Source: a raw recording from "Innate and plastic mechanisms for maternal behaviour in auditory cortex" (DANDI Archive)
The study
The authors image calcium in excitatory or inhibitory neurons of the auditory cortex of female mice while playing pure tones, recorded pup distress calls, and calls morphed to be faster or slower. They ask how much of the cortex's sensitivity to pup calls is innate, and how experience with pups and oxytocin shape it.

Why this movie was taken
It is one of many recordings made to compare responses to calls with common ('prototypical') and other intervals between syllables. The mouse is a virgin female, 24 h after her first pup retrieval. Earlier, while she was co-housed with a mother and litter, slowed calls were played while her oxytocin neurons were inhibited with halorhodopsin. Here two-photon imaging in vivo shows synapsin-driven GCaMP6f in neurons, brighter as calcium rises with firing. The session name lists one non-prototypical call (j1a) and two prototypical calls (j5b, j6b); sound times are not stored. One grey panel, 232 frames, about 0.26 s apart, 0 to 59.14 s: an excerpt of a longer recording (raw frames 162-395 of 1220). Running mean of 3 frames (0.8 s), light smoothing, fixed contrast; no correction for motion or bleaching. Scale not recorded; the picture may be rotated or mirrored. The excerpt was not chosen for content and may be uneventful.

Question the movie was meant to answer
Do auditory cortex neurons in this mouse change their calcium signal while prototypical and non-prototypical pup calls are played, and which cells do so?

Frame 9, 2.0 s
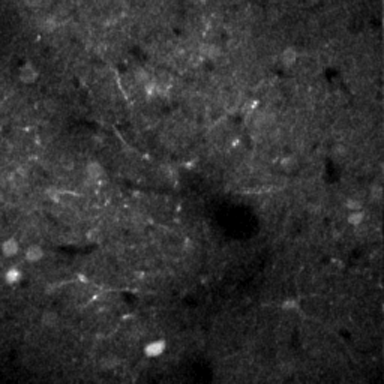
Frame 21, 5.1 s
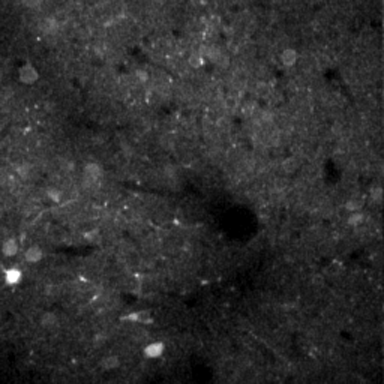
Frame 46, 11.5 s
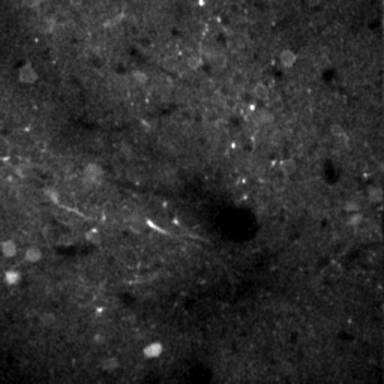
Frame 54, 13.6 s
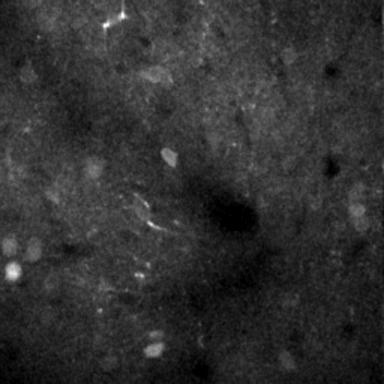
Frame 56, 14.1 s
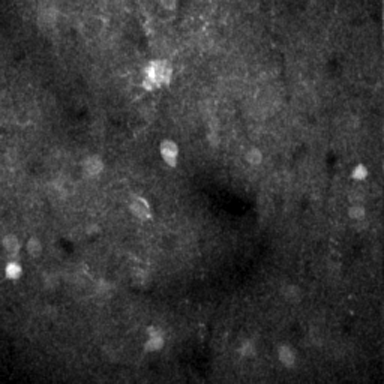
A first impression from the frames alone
Three different activity patterns come back in the same order about 40 s later. Seen: (1) the fibres converging above the void are lit at 1.5-2.0 s and again at 43.3-45.8 s; (2) the triangular soma's neurite, the tapered process and the short thick upper-edge process are lit at about 10.5-13.3 s and again at about 52.2-54.0 s; (3) the spot on the large pale soma, the thin line leading to it and the puncta above the void are lit together at about 17.4 s and again at about 57.3 s. The compact cell's rises at 3.3-4.1 s and 43.5-44.3 s have a similar spacing. The notes treat these as unrelated events. Inference: a repeating stimulus block would make an ordered sequence recur at a fixed lag, and could reveal sound locking although sound times are missing; spontaneous replay or a slow internal cycle would look similar. Against it: lags range from about 39 to 42 s, the pairs were picked after viewing, order within pattern 2 is not preserved, and the vessel branches, arched fibre and radiating cell do not follow this lag.

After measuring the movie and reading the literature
Forty-second repeat of activity is probably chance
Several nerve fibres in a mouse's auditory cortex light up twice about 40 seconds apart, but nearly four hundred bright points taken together show no such repeat, and in another clip of the same spot the same fibres fire with different timing.

Two needed tests could not be run: alignment to sound times, which are not stored, and a search of the full 1220-frame recording. What follows rests on 59 s, which holds only one possible 40 s cycle.

The movie shows a virgin mouse's auditory cortex, crowded with thin processes that flash now and then. The first reader saw three groups of flashes return in the same order about 40 s later and wondered about a repeating sound block or replay.

The flashes are real. In 4 of 6 named items there is a strong pair 39-42 s apart: fibres at 2.6 and 44.0 s, edge process at 13.1 and 52.5 s, neurite and tapered process at 11.8 and 54.0 s, spot at 17.9 and 57.6 s. The same pixels light up, and frames near 2 and 44 s are within 1 px of the usual position. The 3-frame average cannot create a 40 s lag.

The sequence is not supported. Only the fibres lack other events; for the tapered process and spot the lag is 1 of 6 and 1 of 10. The compact cell's early rise is negligible, the puncta fire with two patterns, and order inside the second pattern reverses.

Across 389 bright points in 179 groups, similarity at 39-43 s is at chance (z 1.73, corrected p 0.73), and 8 groups have a 40 s pair against 6-7 expected. These tests detect an inserted repeat in 10% (one run) or 20% of groups, so a repeat in a few units could escape. For the five hand-picked units, chance matches the alignment in 1.7% of runs over all long lags, and in none of 5,000 in the chosen window; with all nine tested units it is 70% and 6.7%. A 30 s band is probably motion.

In rec_15981212, the same field of the same mouse, the fibres light twice about 20 s apart, and both times the tapered process lights with them instead of 9 s later. Fibre pieces stay correlated in both clips (0.82-0.91) while the delayed fibre-to-process correlation falls from 0.57 to 0.12. None of five other movies has a 40 s band after correction; one, from OXTHALO-19, passes only uncorrected.

Mostly independent activity, with a few shared lags noticed by eye, fits best. What causes each flash is untested. The source paper could not be opened. The nearest paper read, PMC2599887, already shows that apparent repeats must beat shuffled data and that in vivo ones may not.

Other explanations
1. Repeating block of pup calls of about 40 s (about 6%). For: calls were played. Against: no population band; different timing in the same field, though that clip had other calls. The needed test, alignment to sound times, cannot be run: no sound times are stored, and 59 s holds one cycle only.

2. Spontaneous replay or slow internal cycle (about 4%). Against: same population tests; no replay of the order in rec_15981212. Not excluded for a few units.

3. Motion or focus (about 3% for the 40 s pairs). Frames near 2 and 44 s are both within 1 px of the usual position and the same thin fibres reappear, so the pair is real. Motion is the likely cause of the 30 s band.

4. Processing (under 2%). The 3-frame mean blurs 0.8 s and cannot make a 40 s lag. Spliced frames are unlikely because other structures differ between paired frames. Excerpting matters: 59 s of 312 s leaves room for one pair per unit near this lag.

5. Sound-driven events with no fixed order: untested and compatible with the best explanation. A search for a shared period found a slow value near 24.9 s (p=0.01, at the edge of the range searched) and no 40 s test was possible that way.

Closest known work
Nearest: PMC2599887 (passages opened). It tests whether repeated motifs of synaptic input exceed surrogates, reports that Mokeichev et al. 2007 found no excess over shuffled data, reproduced that in vivo in mouse cortex, and found an excess in other recordings. Same: apparent repeats must beat surrogates. Differs: intracellular, short time scale.

PMC3689151 (passages opened): spike sequences above chance in hippocampal CA3 ex vivo, calcium imaging, event-swap surrogates. Same: ordered repeats across units. Differs: millisecond precision, slice, positive result.

PMC8376248 (passages opened): ensembles recurring in visual cortex by two-photon imaging, circular-shift controls. Same: recurrence and the kind of null. Differs: somata, no fixed lag.

PMC8387235 (passages opened): responses to played pup calls in virgin auditory cortex; the passages read say nothing on 40 s recurrence.

PMC6664352 (abstract only): review of calcium signals in axons, dendrites and somata.

Left as new: nothing.

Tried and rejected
- First extraction of traces ran out of memory; redone in a check.
- Lag profile in a check had a bump at 41-43 s inside the shuffled band.
- Event counts reached z 3.04 at a 30 s lag, below the corrected limit of 3.49; same lag as the motion band.
- Shared-period search: only 24.3-24.9 s in the top list, p=0.01, not pursued because it sits at the edge of the range.
- The 30 s band was dropped after removing displaced frames; removal also cuts the data from 223 to 160-193 frames.
- Significant or borderline lags in other movies were not pursued: 7.9 s in rec_15981223 (p=0.01) and rec_15981216 (p=0.05), 46.3 s in the jumpy rec_15981232 (p=0.01). 7.9 s is the shortest lag tested, so slow signal tails are a likely cause (inference).
- rec_15981216 matches the field less well (correlation 0.73, fibres faint), so it was not used for timing.
- Not run: many repeats of the injection; injection of only four or five units; the full 1220 frames.

